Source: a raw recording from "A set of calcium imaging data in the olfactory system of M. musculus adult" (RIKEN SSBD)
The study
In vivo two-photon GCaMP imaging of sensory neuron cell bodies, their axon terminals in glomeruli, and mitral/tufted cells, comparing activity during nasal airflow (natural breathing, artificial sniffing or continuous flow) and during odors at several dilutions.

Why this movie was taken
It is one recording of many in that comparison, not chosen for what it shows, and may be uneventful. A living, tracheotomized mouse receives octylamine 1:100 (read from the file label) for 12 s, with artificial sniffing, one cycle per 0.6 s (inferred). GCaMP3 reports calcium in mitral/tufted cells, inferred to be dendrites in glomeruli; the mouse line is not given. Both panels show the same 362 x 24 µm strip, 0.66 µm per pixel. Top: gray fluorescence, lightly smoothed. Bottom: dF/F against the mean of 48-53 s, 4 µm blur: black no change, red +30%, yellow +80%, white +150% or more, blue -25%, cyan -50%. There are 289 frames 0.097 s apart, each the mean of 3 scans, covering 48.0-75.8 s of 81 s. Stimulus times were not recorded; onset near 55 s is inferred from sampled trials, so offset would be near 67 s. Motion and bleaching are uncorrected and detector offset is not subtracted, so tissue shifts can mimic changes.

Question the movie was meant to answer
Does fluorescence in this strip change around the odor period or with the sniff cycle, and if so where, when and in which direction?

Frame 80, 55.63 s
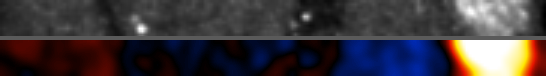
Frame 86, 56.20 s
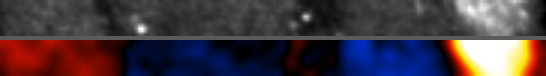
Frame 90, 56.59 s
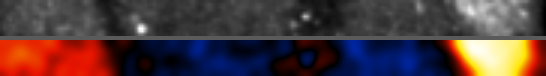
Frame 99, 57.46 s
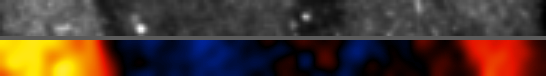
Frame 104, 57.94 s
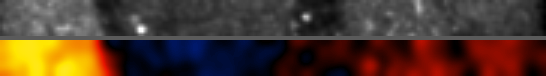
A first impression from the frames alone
Suppression fills a whole glomerulus, removes its sniff rhythm, and gives way to excitation as the strong glomerulus fades. Frames show the neighbour falling 12-15% below baseline, under its earlier troughs, from about 55.5 s. By the notes' measurements the sniff peaks that were due are missing. The decrease spans the territory from the oblique border to the second gap with no evident gradient away from the strong responder, and recovery begins while that responder collapses. Known: juxtaglomerular interneurons can carry interglomerular inhibition, and some odors suppress receptors. Inference: a decrease that follows the glomerular border fits a switch in this glomerulus's own input, or inhibition aimed at it, better than a distance-graded spread. Other territories have little tonic sniff drive to lose, so equal inhibition there could be invisible. The notes report the decrease in all four trials.

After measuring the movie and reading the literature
One glomerulus is silenced before odor excites it
In four of four trials in one mouse, one small processing unit of the smell centre went quiet and lost its breathing rhythm for about two to three seconds when octylamine arrived, then became strongly active.

What cannot be tested comes first: there is no recording of this glomerulus's sensory axons, no inhibitor, no blank and no second field, so the cause is inferred, and the evidence is four trials of one field.

Mitral and tufted cell dendrites in one glomerulus (G3) pulse with the sniff cycle before odor. When octylamine arrives the neighbour G4 flares, and G3 sinks to a flat level below its earlier troughs in four of four trials (-11.5, -15.0, -7.2, -11.3%). Of the first five sniff cycles, 3, 4, 4 and 4 stayed below every pre-odor cycle maximum (one is borderline). The 1.67 Hz rhythm fell below every baseline window while G4 kept strong sniff modulation, so airflow had not stopped. All of G3 takes part, with no consistent slope across it. After 1.9-3.2 s it climbs into strong rhythmic excitation that outlasts the inferred odor period.

Could processing have made this? In-plane registration leaves the fall unchanged. Three-scan averaging leaves about six samples per sniff, and the baseline rhythm is visible through it. The 4-um blur can explain the softened edge beside G4, not a decrease. The depth depends on an unknown offset. Axial movement cannot be excluded in single trials: a compact spot in the gap fell 11.5% in the main movie, but rose in the other three, and the spot in G2 had mixed signs.

Two parts of the first reading change. The suppression is not exclusive: G2 dips 3-4% in four of four trials. And recovery coincides with G4's collapse only in the main movie; in the other three G3 half-recovers when G4 is at 9-14% of peak. In FOV3_20 G3 was already low in the sniff before G4 rose. G4 is therefore a weak candidate for sole controller.

The simplest account is loss of ongoing sniff-linked drive: the fall is no steeper than an ordinary between-sniff fall. I favour broad early bulbar inhibition overtaken by slow excitation (about 50%), with receptor-level suppression a serious rival (about 35%). Imaging G3's sensory axons would decide.

The nearest paper opened, PMC11908152, shows suppressed M/T glomeruli beside excited ones and glomeruli that switch from suppression to excitation with concentration. PMC6597857 notes that detection depends on baseline activity. What remains is the switch in time within one exposure. The probable source, Iwata et al. 2017, and Economo et al. 2016 could not be read and may already show it. Ordinary in kind, clean in form.

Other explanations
1. Receptor-level suppression (inverse agonism or antagonism) followed by excitation of the same sensory neurons (about 35%). For: border-following, rhythm stops, recovery not locked to G4. Against: needs a second slow process under constant odor. G2 dipping too does not exclude it. M/T data alone cannot separate it from the leading account.
2. Inhibition from G4 aimed at G3 (about 10%). For: onset within about one sniff, similar duration. Against: G2 also dips (4 of 4); lag from G4 half-fall to G3 half-recovery 0.19, 0.77, 1.16, 0.96 s; in FOV3_20 G3 was low before G4 rose.
3. Distance-graded spread from G4. Against: no consistent slope within G3, steps at borders. Not excluded between glomeruli, since the farther G2 dips less.
4. Motion, focus, bleaching or detector droop (about 4%). For: spot changes of up to 12% in single trials, gap-2 spot down in the main movie; axial movement cannot be measured in one plane. Against: in-plane registration leaves G3 unchanged, spots have no consistent sign, G3 recovers, gap 2 and G1 do not fall with it.
5. Airflow pause (about 1%): G4 is sniff-modulated then.

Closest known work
Nearest opened: PMC11908152, two-photon imaging of M/T glomeruli in awake mice. Same: whole glomeruli suppressed by odor beside excited ones, excitation and suppression correlated, 'decreasing-increasing' glomeruli, explained by intra- and interglomerular inhibition. Differs: the switch is with concentration. Left as new: a switch in time within one exposure, with loss then return of the sniff rhythm, in one glomerulus of one field.
PMC6597857 (opened): states that about a third of MTCs show odor suppression of ongoing activity in earlier reports, and that detection depends on baseline activity. Differs: cells, single inhalations.
PMC6474342 (Economo 2016; tried, not in open collection): selective inhibition among glomeruli, by title and citation only; it may contain this.
PMC13116878 (opened): airflow-dependent basal glomerular activity that permits graded decreases. Differs: no within-odor switch in passages read.
PMC7335155 (opened): inhibitory responses and antagonism in sensory neurons in vivo; supports the receptor rival.
PMC4219419 (opened): slow temporal changes in mitral cells during long odors; no whole-glomerulus suppression then excitation in passages read.

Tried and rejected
In-plane motion as cause: registration leaves G3 unchanged. Airflow pause. Distance slope within G3: no consistent sign. G3-only suppression: rejected, G2 dips in 4 of 4. Compact spots as a perfectly stable control: rejected, they vary by up to 12% without consistent sign. Dip proportional to baseline sniff amplitude: consistent within G3, confounded, and G2 does not fit. G4 peak as predictor of G3 depth: G4 peaks nearly equal while depth doubles, n = 4, not tested further. Searches for a within-odor switch in M/T glomeruli: none found, key papers missing from the collection.

